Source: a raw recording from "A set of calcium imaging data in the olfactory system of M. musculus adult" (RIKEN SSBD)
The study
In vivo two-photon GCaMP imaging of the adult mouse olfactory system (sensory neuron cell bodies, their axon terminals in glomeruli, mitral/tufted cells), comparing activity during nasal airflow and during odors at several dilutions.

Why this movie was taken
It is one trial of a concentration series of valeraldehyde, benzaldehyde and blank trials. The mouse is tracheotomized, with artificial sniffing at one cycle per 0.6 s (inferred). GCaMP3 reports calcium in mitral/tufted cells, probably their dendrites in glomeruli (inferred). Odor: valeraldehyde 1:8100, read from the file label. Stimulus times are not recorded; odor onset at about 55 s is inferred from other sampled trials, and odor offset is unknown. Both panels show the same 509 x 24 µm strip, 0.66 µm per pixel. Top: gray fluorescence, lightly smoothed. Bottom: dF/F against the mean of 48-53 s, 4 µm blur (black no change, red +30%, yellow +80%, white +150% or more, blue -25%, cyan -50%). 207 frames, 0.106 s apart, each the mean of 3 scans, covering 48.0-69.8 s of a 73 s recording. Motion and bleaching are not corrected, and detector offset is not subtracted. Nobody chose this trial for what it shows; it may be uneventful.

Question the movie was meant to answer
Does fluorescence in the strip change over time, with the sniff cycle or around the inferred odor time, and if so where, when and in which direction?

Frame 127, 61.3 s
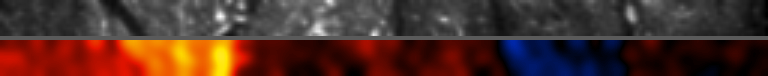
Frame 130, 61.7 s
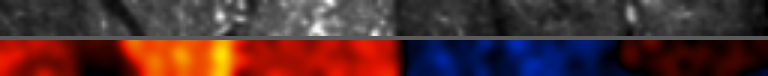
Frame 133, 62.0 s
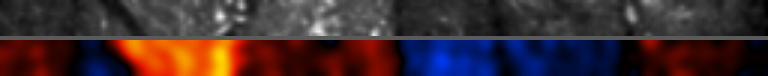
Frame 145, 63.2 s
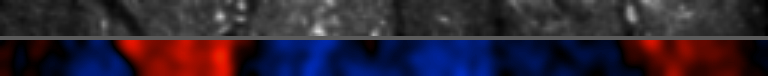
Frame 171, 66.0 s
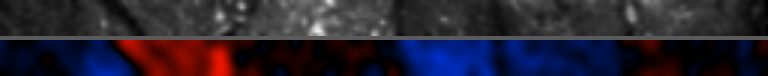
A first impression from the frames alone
Long post-odor silence: level and sniff rhythm are both lost, then the late crests grow back. Seen: this tuft falls from about 38% above its mean near 61 s to about 14% below within about a second. It stays 10-17% low for several seconds with its sniff swing almost flat. Its crests then return from about 68 s (about 5% below at 68.0 s, baseline at 69.8 s), while troughs still reach about 14-16% below. The neighbouring bright and far territories keep their rhythm, and bleaching cannot reverse. Known: suppressed mitral/tufted calcium usually accompanies reduced glutamate input in other work. Inference: sensory terminals are depressed after odor, or slow local inhibition outlasts it. Flattening of the rhythm favours lost rhythmic input over a plain offset. The movie ends before recovery is complete.

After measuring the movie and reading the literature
One bulb glomerulus falls quiet after valeraldehyde ends
In one mouse, one odor-processing unit that valeraldehyde had strongly excited fell below its resting calcium level for several seconds after the odor and lost about two thirds of its sniff rhythm, in both valeraldehyde trials opened; the cause was not tested.

What cannot be tested here comes first: there is no recording of sensory input, no blocker and one trial per condition, so the cause stays open.

In the olfactory bulb each glomerulus collects axons of one receptor type, and mitral/tufted dendrites there can follow the sniff even without odor. The glomerulus beside the brightest one is strongly excited by valeraldehyde 1:8100 from 55 to about 61 s. Its calcium then falls with a 0.6 s time constant and settles about 14% below its mean, with crests beneath the earlier troughs. The sniff-locked swing drops from 4.1 to 1.4, with similar phase. Swing begins to return near 66 s, ahead of the level. The bright neighbour keeps nearly all its rhythm and the strip does not move.

Averaging three scans per frame, smoothing and the dF/F baseline cannot create this: they act alike on every territory, while only some change, and a 0.6 s cycle is well sampled at 0.106 s. The display offset affects the size of the dip (14 or 25%). The excerpt ends at 69.8 s, so full recovery is unseen, and slow drift may hold the level down.

In the same glomerulus the full effect is in 2 of 5 trials, both valeraldehyde. Benzaldehyde 1:300 gives a late partial dip; benzaldehyde 1:8100 and the blank do not. Within this glomerulus the dip orders with its own excitation, and recovery is slower after the stronger valeraldehyde, on one trial each.

It is not a general aftermath of excitation. Of 14 strongly excited territory-trial pairs, 2 showed it, both this glomerulus; 9 were still above baseline and uninformative, and 3 had returned without it. Joint loss of level and rhythm also occurred during the stimulus window in 5 pairs, including two territories in the blank without preceding excitation. The blank is therefore not an empty trial, and the first reader's argument that flattening favours depressed input is not specific.

Sensory adaptation remains slightly favoured (about 45%) over inhibition (about 35%). Suppressed mitral/tufted calcium usually goes with less glutamate (PMC8059884), but inhibiting relay neurons could do that too. Suppression survives GABA-B block, and minutes-long habituation is peripheral; yet the bulb itself adapts, and in rat blocking the nerve spared respiratory locking.

The observation stands, corrected: rhythm is cut to a third, returning from 66 s. Post-odor suppression and adaptation are known in kind. What may be new is the cut in resting sniff rhythm in one glomerulus; the probable source paper could not be read.

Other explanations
1. Slow local or lateral inhibition outlasting odor (about 35%). For: R1, only briefly excited, also dips with reduced rhythm; Bright and Hot in the blank are silenced without prior excitation; APV+NBQX eliminated suppressive M/T responses elsewhere. Against: the dip in Target orders with its own excitation; Bright beside it keeps its rhythm. GABA-B specifically is disfavoured.
2. Intrinsic after-hyperpolarisation of mitral/tufted cells (about 8%). For: abrupt, follows excitation. Against: lasts over 5 s; other strongly excited territories lack it. Not tested.
3. Residual odor inhibiting the receptors (about 5%, inference). Hot and L decay slowly, so odor may linger.
4. Indicator floor or GCaMP3 nonlinearity exaggerating the loss of swing (about 4%). Both valeraldehyde trials settle at nearly the same level (28.3, 28.2), but a residual swing persists.
5. Bleaching, motion or focus (about 2%). XY shift 0.05 px, partial recovery, neighbours differ. Z drift not measured separately.
6. Weaker artificial sniffing (about 1%). Bright and R2 keep or gain rhythm.

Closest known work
Nearest opened: PMC8059884 (passages): M/T calcium suppression nearly always accompanied by glutamate suppression; possible causes named are OSN adaptation, receptor inhibition, or inhibition of external tufted cells. Same: suppressed M/T dendritic calcium. Differs: scored until 0.5 s after offset, not a several-second aftermath or loss of resting sniff rhythm.
PMC8578712 (opened): M/T suppression survives GABA-B block; eliminated by APV+NBQX.
PMC4585128 (opened): 30 s odor habituates later glomerular responses for minutes, peripheral in origin. Differs: tests later odor pulses.
PMC8474650 (opened): the bulb itself contributes to M/T adaptation.
PMC8369031 (opened): adaptation review citing Lecoq 2009; Lecoq (PMC6666444) was not openable.
PMC3166066 (opened): olfactory nerve lidocaine left spontaneous M/T firing and its respiratory locking unchanged in rat.
PMC13116878 (opened): basal glomerular activity depends on airflow and OSN spiking.
PMC3578271 (opened): inhibited and OFF juxtaglomerular cells. PMC8127944: nothing on this.
Left as new: only the description of a post-odor cut in one glomerulus's resting sniff rhythm, its swing returning before its level.

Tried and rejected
Whole-strip motion estimates in both benzaldehyde movies gave impossible shifts because a territory brightened; on a high-passed central crop shifts were 0.15 px or less. ROIs in other movies were first unaligned by up to 11 display px, then re-aligned for Target, Bright, Hot and R1; the 30-pair count uses the unaligned ROIs of checks and is approximate. Full silence rejected: a third of the rhythm remains. Spill-over rejected by phase. The blank as a clean negative rejected: Bright and Hot drop at 55 s and rebound near 61.3 s, R1 and R2 rise, so something changed in the air stream or the label is incomplete. A general rule that strong excitation leaves silence rejected by the count. Swing-before-level recovery may be partly slow drift: Bright also sinks to -13% (gray scale) while keeping most of its rhythm. Not run: formal bleaching correction, Z-drift test, other dilutions.

